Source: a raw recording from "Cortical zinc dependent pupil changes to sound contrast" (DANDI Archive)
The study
Awake head-fixed mice heard random-chord background sounds of equal mean level but low or high contrast (narrow or wide spread of levels), while auditory cortex was imaged and the pupil filmed. Zinc signalling was tested with the extracellular chelator ZX1 or ACSF vehicle infused into auditory cortex, and with mice lacking the vesicular zinc transporter ZnT3.

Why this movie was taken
It is one of many trials collected to compare contrasts and zinc conditions; nobody chose it for what it shows. Wild-type C57BL/6J male, 44 days old, after ACSF vehicle infusion. Two-photon imaging of right auditory cortex, 5 frames/s, 0-33.8 s, 170 frames. Left: GCaMP6f fluorescence (CaMKII promoter, mainly excitatory neurons; brighter as calcium rises with firing). Right: dF/F against each pixel's 25th percentile in the clip, black -12.4% to white +80.8%; field-wide mottling there can be the brain shifting in depth. No sound 0-4 s; high contrast (40-70 dB) 4-14 s; low contrast (50-60 dB) 14-24 s; no sound afterwards. Authors' motion-corrected copy, three-frame smoothing, fixed display contrast. Scale unknown; orientation may be rotated or mirrored; eye not shown.

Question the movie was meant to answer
Does fluorescence in auditory cortex change when sound starts, switches contrast or stops, and where, or does it vary independently of the sound?

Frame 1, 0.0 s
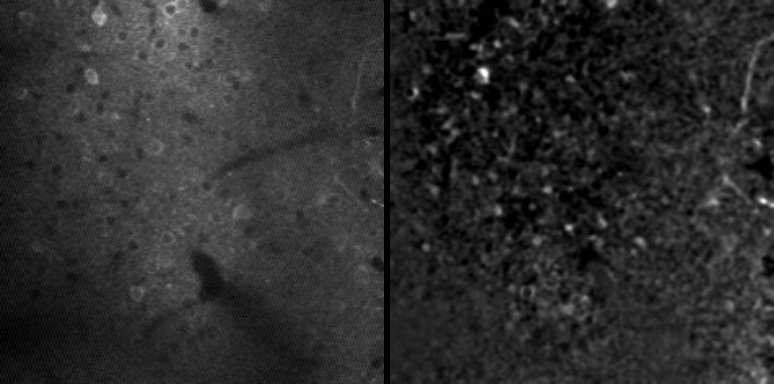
Excitatory neurons of auditory cortex fill this field, their GCaMP6f-bearing cytoplasm forming rings around darker nuclei. Between them lies neuropil, a mesh of dendrites and axons whose pooled calcium signal gives the diffuse glow. Small dark discs are probably unlabelled cell bodies or dim nuclei, and blood vessels, which carry no indicator, cast the dark bands. When a neuron fires, calcium enters through voltage-gated channels, and GCaMP6f brightens quickly but fades over several hundred milliseconds, so it blurs individual spikes.

Known from other work, auditory cortical neurons adjust their gain to sound contrast, and synaptic zinc, loaded into glutamate vesicles by ZnT3, modulates these responses. Vehicle should leave that zinc in place, so this trial samples the intact system as sound starts, drops in contrast and stops.

Now, in silence, activity looks sparse and uneven. One ring-shaped soma is well above its own baseline, as are scattered puncta and thin neurites beyond the narrower vessel, probably dendrites or axons, while most somata are close to baseline. These could reflect spontaneous firing in an awake animal, but a slight depth shift bringing a fine process into focus would look similar, and one frame cannot separate them.

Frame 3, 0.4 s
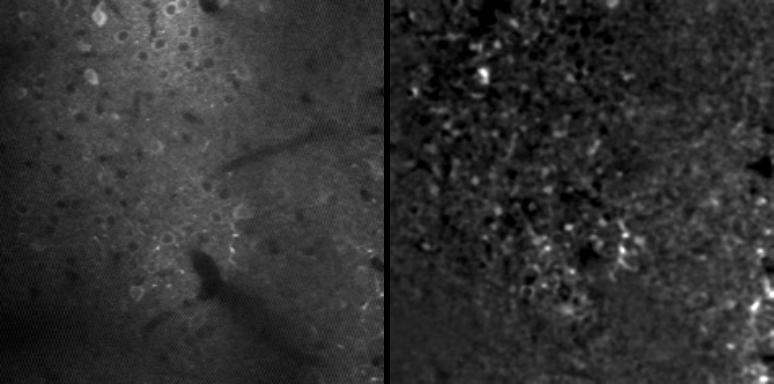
The tissue brightens broadly in the first 0.4 s of the recording, still in silence, and the visible set of fine processes changes with it. Mean fluorescence climbs by about 3%, more at the margin beyond the vessels. A brief population discharge reaching the neuropil is possible, perhaps evoked by the noise of the scanner starting, but that is a guess, and a slight shift in depth would also change the glow. The thin neurites beyond the narrower vessel fade as branched, beaded processes brighten next to the wider vessel and further out at the margin. Some somata also change visibility: one ring above the narrower vessel dims, while rings and dark nuclei beside the wider vessel become clearer. Firing alone would not readily make nuclei and cell outlines come and go together, so depth shift probably contributes and weakens spontaneous firing for the neurites noted earlier.

A calcium transient in one dendritic or axonal branch could also light up connected beads like these, so the brightest branch stays ambiguous. The soma that began well above baseline stays bright, so it is less easily explained by this shift. The background sound has not begun, so these are not responses to it.

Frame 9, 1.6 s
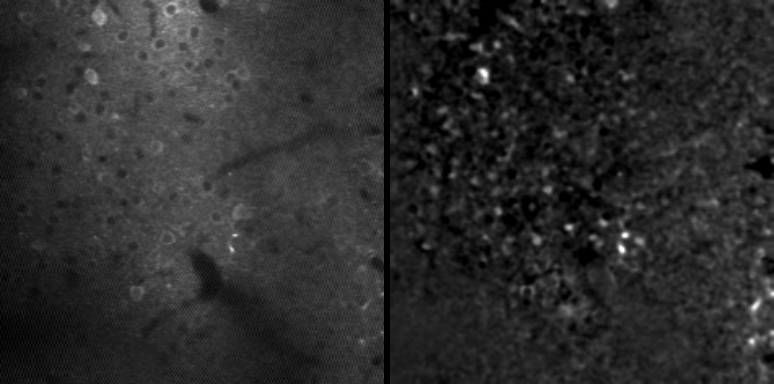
A branch beside the wider vessel, dendritic or axonal, probably carries a spontaneous calcium transient. Its two beads and their thin links brighten together to a peak at about 0.8-1.0 s, then the links fade while the beads stay well above baseline at 1.6 s. A rise over a few tenths of a second and a slower fall suit GCaMP6f, though the smoothing blurs the timing. The beads may outlast the links because these swellings hold more indicator or more calcium.

The field-wide glow also peaks at 0.4-0.6 s and by 1.6 s has sunk back about 3%, so the start of the recording brought a passing rise across the tissue as well as in this branch. Depth drift still competes with a calcium reading. Fine processes on the other side of the wider vessel and a short neurite near the narrower vessel also fade by 1.6 s, and the rings beside the wider vessel lose some clarity, as if the plane were moving on and leaving only the beads in focus. The bright soma holds steady, so it shows no new burst and may be firing persistently or simply differ from its later baseline. All this happens in silence, showing that fluorescence varies without the background sound.

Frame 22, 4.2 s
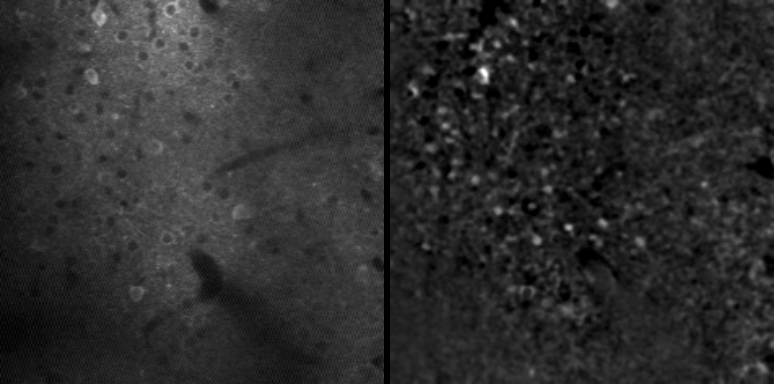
One neuron beyond the narrower vessel probably has a brief spontaneous burst before any sound, letting calcium into several of its dendrites. A long, thin branch near the field margin is invisible at 2.0 s, lit along its length by 2.4 s, brighter at 2.8 s and almost gone by 3.4 s. Short segments nearer the narrower vessel, set around a faint diffuse glow that may be an out-of-focus soma, appear and fade with it. Vessels and most somata change little meanwhile, which favours calcium entry during spikes, spreading through the branches too fast to follow at 5 frames/s. Because nearby puncta fade just as the branch appears, a tilted process crossing the focal plane remains possible.

The paired beads beside the wider vessel stay bright to 2.0 s, then dim together and are largely gone by 2.8 s, consistent with calcium being cleared, or with lost focus. The bright soma stays high.

Sound began at 4.0 s. By 4.2 s mean fluorescence has just begun to climb, about 2% above its level at 3.8 s, mainly in the cell-rich area away from the vessels. This could be the start of a population response in the neuropil, but a new dark rim along the wider vessel suggests that the tissue is moving too.

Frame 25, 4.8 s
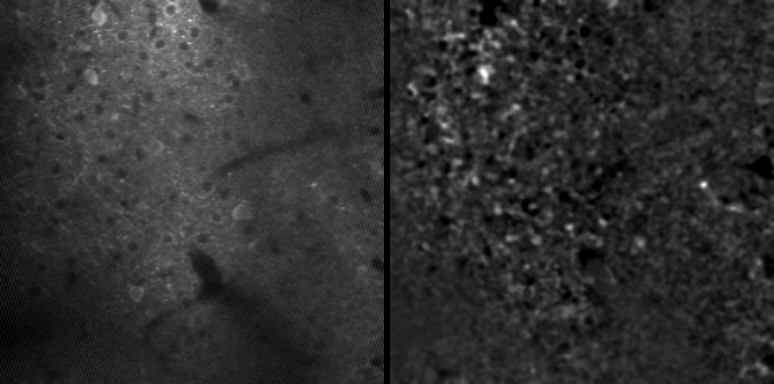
The auditory cortex brightens broadly as high-contrast sound begins. Between just before the sound and 4.8 s, neuropil fluorescence rises by about 4%, and by around 10% in the cell-rich area away from the vessels, while the margin beyond the vessels hardly changes. Thousands of dendrites and axons add to the neuropil signal, so synchronous sound-evoked input and firing could produce such a rise within a few tenths of a second.

The tissue also seems to have shifted in depth at the same moment, perhaps because the animal moved when the sound began. Several somatic rings near both vessels lose definition while fine neurites sharpen between the cells, dark cell bodies gain more than bright ones, and the persistently bright soma looks more filled, as if cut nearer its cap. The shift probably explains some of the brightening, so the sound-evoked share cannot be separated here.

A single bead and the short process linked to it, beyond the narrower vessel, probably take up calcium too. The bead, faint at 4.2 s, climbs to a clear peak by 4.6-4.8 s, and its link and a neighbouring swelling brighten with it. This timing suits a sound-evoked transient in a dendrite or axon, but similar events occurred in silence.

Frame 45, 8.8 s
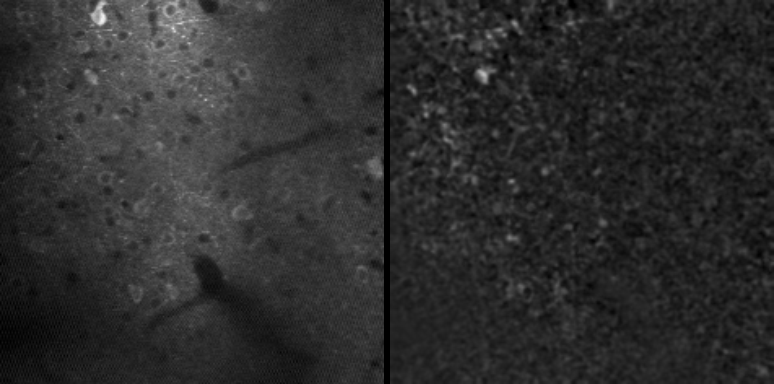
The tissue probably drifts slowly in depth through the high-contrast sound, bringing different cells into the focal plane. Between 4.8 and 8.8 s a large soma at the field edge above the narrower vessel brightens strongly, another appears at the margin beyond that vessel, several rings gain clear outlines, and a side branch of the wider vessel sharpens. Both somata were well below their own baseline at 4.8 s and only climb back to it, over about 2-3 s. This gradual rise, shared with a vessel that holds no indicator, fits movement better than firing.

The persistently bright soma dims and shrinks as the mottling fades, so its early elevation was probably largely a matter of depth rather than the persistent firing I suggested.

The bead beyond the narrower vessel had fallen to half by 5.4 s and to little by 5.8 s, consistent with a brief calcium transient, and does not return. The broad glow that rose at sound onset eases only slightly and at 8.8 s is still about 3% above its level just before the sound. Sustained sound-driven activity in the neuropil could hold it there, but so could the new focal depth.

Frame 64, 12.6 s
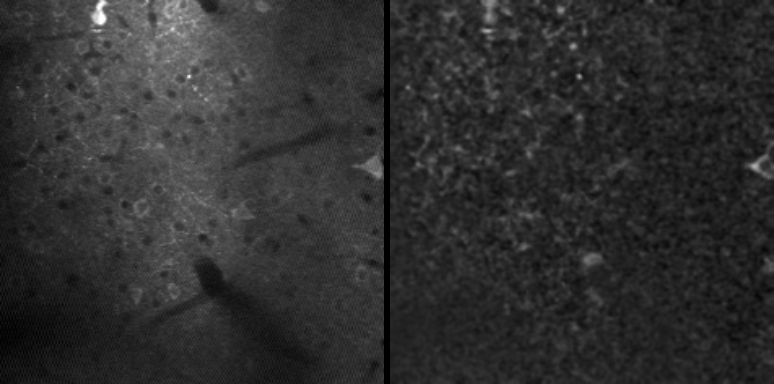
The tissue probably makes one quick shift in depth just after 8.8 s and then settles, so a new set of cells stays in focus through the rest of the high-contrast sound. By 9.4 s the soma that was bright from the start has fallen close to baseline, while the cell at the margin beyond the narrower vessel has become triangular with a process, probably a pyramidal neuron and its dendrite. Its rim rises above baseline but its centre does so much less, as expected if the plane now cuts a wider section; firing should brighten the cytoplasm it already showed. Another soma, beside the narrower vessel's tip, changes from rounded to angular.

A bead in a short row of neurite swellings brightens at the same step and holds for over 3 s. Sustained calcium is possible, but focus explains it better than a single transient. The patch over the wider vessel's end at 12.6 s probably reflects slight vessel movement against a dark baseline.

The broad glow stays level within about 2% over this interval, neither building up nor adapting away. Because the plane has changed since the silence, its level can no longer be compared safely with the tissue before the sound.

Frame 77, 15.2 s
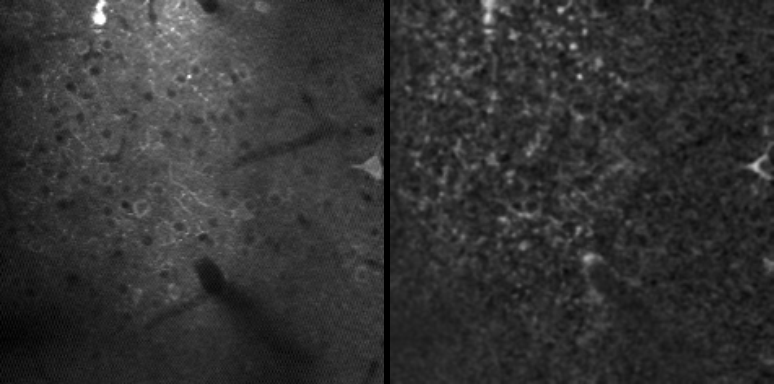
The auditory cortex shows no abrupt change as the sound drops to low contrast at 14.0 s, and the tissue holds nearly the same focal plane across the switch. The rings beside the wider vessel's side branch remain visible through 15.2 s, and the angular soma near the narrower vessel's tip loses only a little contrast. Branched processes between the two vessels strengthen slightly from 13.4 to 15.2 s, but they begin before the switch. Known contrast adaptation changes how strongly neurons respond to a given sound, and two sounds of equal mean level can leave total activity similar, so a flat average does not rule it out.

Mean fluorescence creeps up by about 2-3% between 12.6 and 15.2 s. It starts more than a second before the switch and crosses it without a step, so slow drift or gradual calcium change explains it better than the new contrast.

The wider vessel's end shows that small movements continue: its bright rim and dark core appear at 13.4 s, weaken by about 14.0-14.4 s and return by 14.8-15.2 s. The triangular neuron holds steady, showing no new transient. Weak or sparse responses to the switch could still be hidden.

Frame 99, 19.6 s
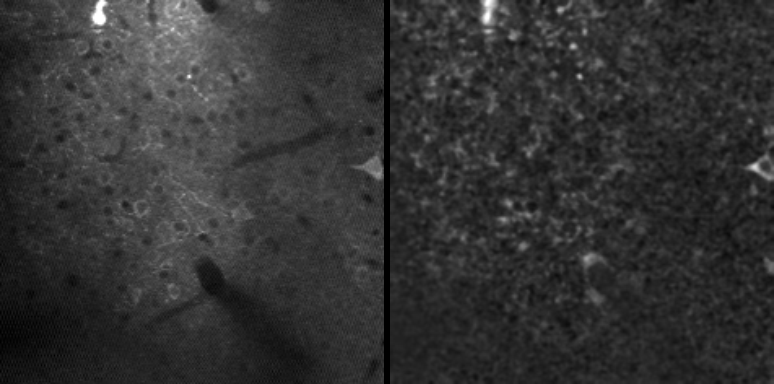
The tissue wobbles slightly in depth during the low-contrast sound, but largely the same cells stay in the focal plane. The somatic rings beside the wider vessel's side branch lose about a fifth of their contrast around 18.0-18.2 s and recover by 19.6 s, while the large ring and the angular soma scarcely change. Fine processes between the vessels remain visible throughout, looking straighter when the rings weaken. Repeated small changes among the same structures fit displacement, perhaps from the animal's movement, better than firing.

At 18.2 s dark patches and mottling briefly spread across the cell-rich area, while a bead there brightens and then dims by 18.8 s. Calcium could contribute to that bead, but the simultaneous shift leaves it ambiguous. Mean fluorescence dips by about 2% near 19 s and returns, probably with the same movement.

The triangular neuron stays steady. With the plane this stable over nearly 6 s of low contrast, the absence of a broad, sustained rise or fall means more than it did earlier, though sparse responses in single neurons could still be missed.

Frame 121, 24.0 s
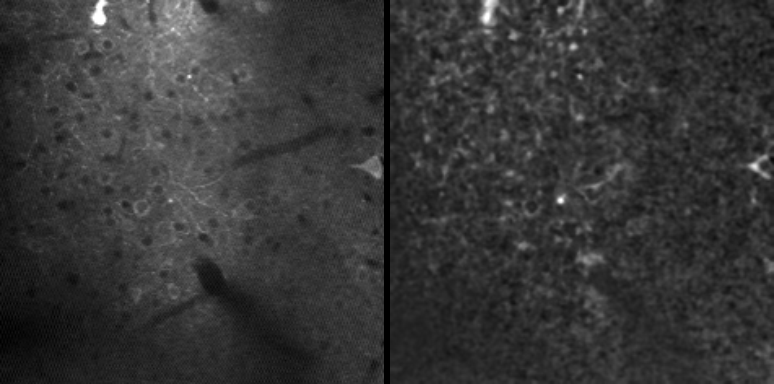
One excitatory neuron probably fires a brief burst late in the low-contrast sound, letting calcium into much of its dendritic tree. At 22.4-22.6 s, several short neurite segments light up together in the cell-rich area away from the vessels, arranged roughly around a diffuse glow that may be an out-of-focus soma or branch point. They are absent at 21.8 s and essentially gone by 23.2 s. Nearby rings, puncta and vessels barely change, so this is a stronger case for real activity than the earlier swaps, though a very brief movement cannot be excluded. It comes over 8 s after the contrast switch, so nothing ties it to that change.

As the sound stops at 24.0 s, the tissue brightens broadly and abruptly. Mean fluorescence is already about 3% above its level at 23.0-23.6 s, and a bead near the narrower vessel's tip, dim until 23.6 s, lights up in this same frame together with branched processes beside it. The angular soma nearby keeps its outline, so these processes probably carry calcium rather than having moved into focus. The timing suits the start of an offset response, but at 5 frames/s and with smoothing, activity just before the end of the sound cannot be ruled out.

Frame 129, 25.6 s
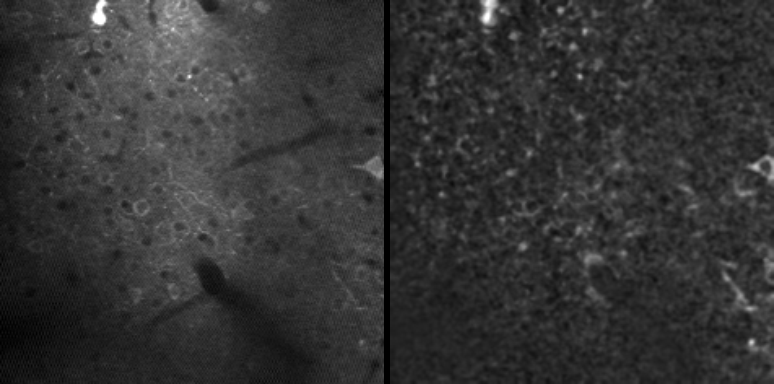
The auditory cortex brightens broadly just after sound stops, probably an offset response in the neuropil. Mean fluorescence peaks at 24.2-24.4 s about 5% above its level before offset, with more than nine tenths of the field rising, and most of the rise is lost by about 25.4 s. Bright somata, neuropil and dark cell bodies rise by similar fractions and cell outlines largely stay put, which fits calcium entering many processes better than a change of plane, though movement as the sound ends could contribute. In other mouse work, off-responses follow long tones and involve slow disinhibition [PMC5043382]; this sound lasted 20 s.

Single neurons join in. The bead and branch near the narrower vessel's tip peak at 24.2 s and fade over the next second. Segments in the cell-rich area away from the vessels emerge at 24.2 s, stand out along a branching path by 24.6-24.8 s and largely fade by 25.4 s, repeating the pattern of 22.4-22.6 s, so the same neuron probably fired again.

Beyond the narrower vessel, a long branch near the far margin and short segments also start to brighten between 24.2 and 24.8 s and stay raised to 25.6 s. They follow the tracks of the pre-sound burst at 2.4-3.0 s, so the same neuron is probably becoming active.

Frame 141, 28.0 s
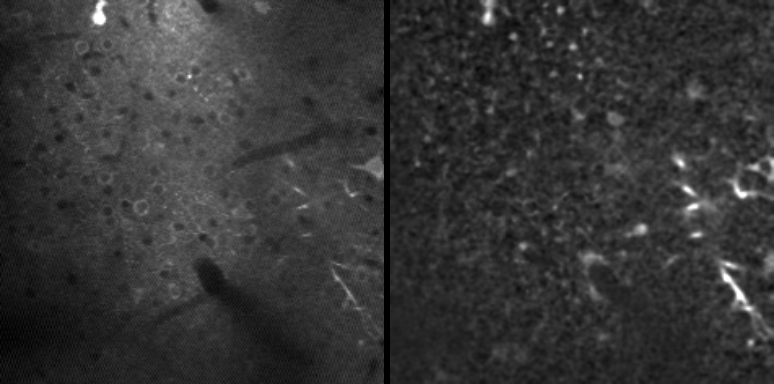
The neuron beyond the narrower vessel probably fires much more strongly now and keeps firing, filling its dendrites with calcium. Four short segments, a bent process beside the triangular neuron and a long branch near the field margin, already weakly raised since soon after sound offset, brighten steeply together by 26.0 s and stay high to 28.0 s. Several point toward a diffuse glow that grows from about 26.8 s, probably an out-of-focus soma or branch point. Over 2 s without decay suggests repeated spikes, as one brief GCaMP6f transient would fade. The lit tracks match those of the burst at 2.4-3.0 s, before any sound, so this cell does not need sound to fire.

The tissue also shifts a little: by 28.0 s, branches between the vessels weaken. The lit segments persist through that, favouring activity, though a stable new depth could contribute.

The firing starts weakly within a second of sound offset and surges nearly 2 s after it, so a prolonged offset effect and spontaneous firing both remain possible. A rise in arousal is a poor explanation, because the pupil had been narrowing throughout the trial and stayed near 63% of its pre-sound size. The broad offset glow has subsided, and no other comparable rise crosses the field.

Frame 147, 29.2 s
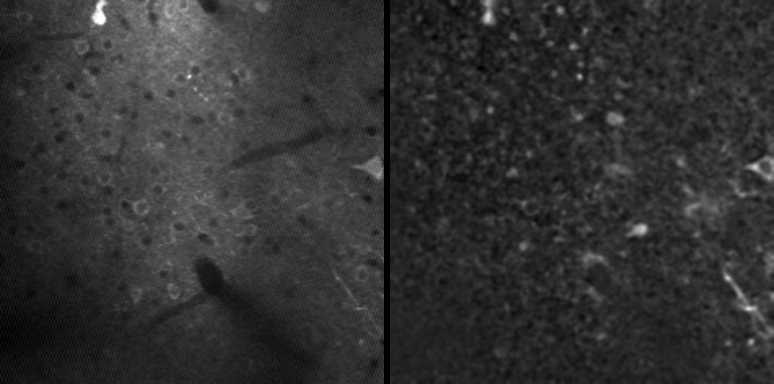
The neuron beyond the narrower vessel probably stops firing, or slows sharply, and clears calcium from its dendrites. Its short segments, the bent process beside the triangular neuron and the long branch near the margin stay bright to about 28.2 s, then dim together over the next second without changing place; only part of the long branch remains clearly lit at 29.2 s. The shared, gradual decay suits GCaMP6f and strengthens the case for one active cell. The diffuse glow outlasts several segments, as expected if it is the soma, since thin dendrites generally clear calcium faster, though defocus could contribute.

As that cell falls silent, another excitatory neuron, near the tip of the narrower vessel, probably starts to fire: its cytoplasmic ring emerges from 28.0 s, reaches about 45% above baseline at 28.4-28.6 s and is still raised at 29.2 s. A separate swelling with a short tail, between the vessels, peaks at 28.4 s in step with it, and a nearby punctum does the same. Shared input or one spreading arbor could explain the coincidence; depth movement may add, though most cells and vessels keep their outlines. These events come over 4 s after sound offset, with no large change across other somata or the neuropil, and look independent of the sound.

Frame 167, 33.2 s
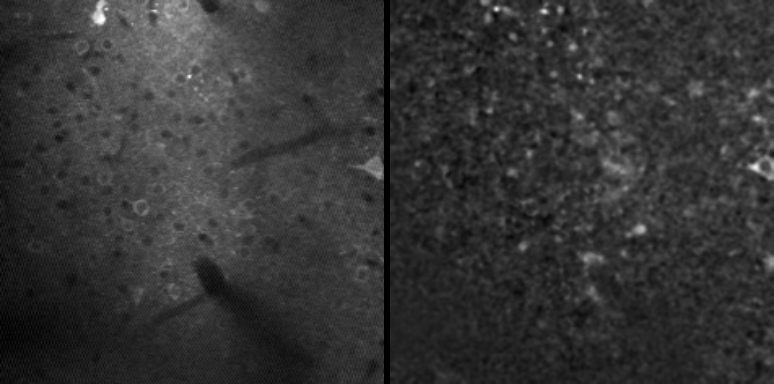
The excitatory neuron near the tip of the narrower vessel probably fires a second, stronger burst, the movie's clearest somatic calcium transient. Its ring, about 30% above baseline after its first transient, climbs again from 29.8 s to nearly 80% at 30.6-30.8 s, is about 50% up at 31.2 s and only modestly raised from 31.8 s. The cell keeps its ring shape and place while neighbouring rings and vessels barely change, so calcium entry during spikes explains this better than focus, and the decay suits GCaMP6f clearing after firing slows. At about 6.6 s after sound offset, the peak looks spontaneous; with the pupil near its smallest of the trial, heightened arousal is unlikely to have driven it.

The neuron beyond the narrower vessel finishes its decay, its long branch and diffuse glow largely gone by 30.6 s. The tailed swelling does not simply dim: it rises again to a second peak near 30.0 s, loosely in step with the soma, and is still about 40% raised at 33.2 s. Repeated activity, perhaps driven by shared input, fits better than a single transient, with depth change possibly adding. Puncta appearing near the margins by 33.2 s may reflect further drift. Other somata show no comparable change, and the neuropil varies by only about 2%.

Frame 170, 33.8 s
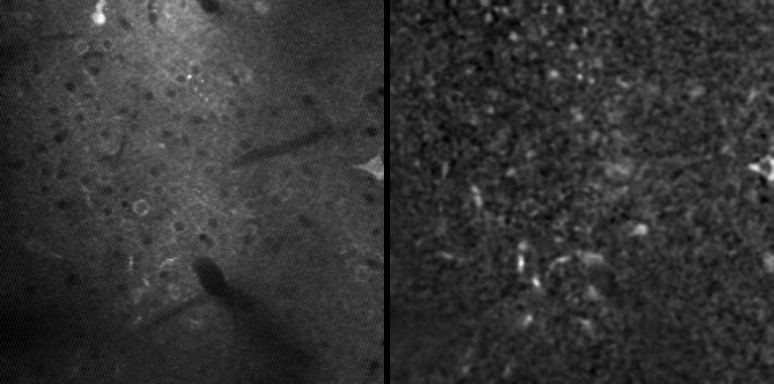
One excitatory neuron near the wider vessel's side branch probably begins a burst as the recording ends, with calcium entering several of its dendrites. Short segments, beads and a curved process on both sides of that branch, hardly visible at 33.2 s, emerge together by 33.6 s and are brighter at 33.8 s. Their shared rise resembles the earlier dendritic events, but no soma is identifiable and the clip stops before any decay could confirm a transient. Depth drift competes: some rings away from the segments lose clarity, and the wider vessel's bright rim and dark core strengthen, then weaken. The tailed swelling stays raised.

Nearly 10 s after sound offset, this activity looks spontaneous, and it comes with the pupil at its narrowest, so it does not need high arousal. Across the trial, the tissue brightened broadly at sound onset, where a depth shift is mixed in, and at sound offset, where the plane was steadier; nothing comparable marked the contrast switch. Strong transients in single neurons were local, came both before the sound and after it, and mostly did not follow the sound's timing. One trial cannot show how reliable any of these responses are.

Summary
Excitatory neurons in auditory cortex report firing through GCaMP6f: spikes admit calcium into somata and dendrites, and the signal outlasts them by several hundred milliseconds. In the opening silence (0-4 s), the field brightened briefly at 0.4 s and one neuron beyond the narrower vessel probably fired at 2.4-3.0 s. As high-contrast sound began, neuropil rose by about 4% while the tissue also shifted in depth. Drift and a step by about 9.4 s replaced many visible cells. The plane was then fairly steady through the switch and low contrast (14-24 s).

At sound offset the whole field brightened by about 5%, peaking at 24.2-24.4 s and largely fading within about 1.5 s. One neuron's dendrites lit at 22.4-22.6 s and again at 24.2-25.4 s. The neuron beyond the narrower vessel began to brighten after offset, surged by 26.0 s, held to about 28.2 s and decayed. A soma near that vessel's tip fired at 28.4 s and more strongly at 30.6-30.8 s, and another group of segments was rising at 33.6-33.8 s. Zinc was probably intact under vehicle, but this trial cannot show its role.

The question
Yes, partly. Fluorescence rose broadly with sound onset (4.0-4.8 s), most in the cell-rich area away from the vessels, though movement is mixed in. It rose again with offset (24.0-24.4 s), across nearly the whole field and with cell outlines largely unchanged, which makes a calcium response more likely there. The contrast switch (14.0-15.2 s) brought no step beyond a slow creep of 2-3% that began earlier. Local transients also came independently of sound, most convincingly at 2.4-3.0 s and in one soma at 28.4 and 30.6 s. Among five other trials examined from other animals, onset of high contrast or a switch to it usually went with a rise, while an offset rise was not consistent. Movement and single trials limit this; contrast adaptation remains untested.

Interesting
The same dendritic tracks beyond the narrower vessel lit before the sound (2.4-3.0 s) and after it (26.0-28.2 s), around a diffuse glow. One neuron's spikes may have invaded much of its tree, or a dendritic calcium spike may have done so. I am fairly confident of one cell, but not of the mechanism. Fast volumetric imaging or sparse labelling with somatic recording could test this.

Local transients continued after offset while the pupil narrowed steadily to about 58% of its pre-sound size. Rising arousal is therefore a poor explanation. Release from sound-driven inhibition, a quieter brain state with spontaneous bursts, or chance could contribute. Confidence is low. Aligning many trials, including silent ones, to pupil size and sound offset would separate these.

One soma at the field edge looks very bright and filled, without a visible dark nucleus (9.4-33.8 s), brightening until about 24 s and then dimming. It may carry excess or nuclear GCaMP6f, which can alter calcium handling, or be cut away from its nucleus, but its brightness exceeds the display range, which could hide a nucleus. I am unsure; unclipped data, a depth stack with a nuclear marker, then histology, would tell.

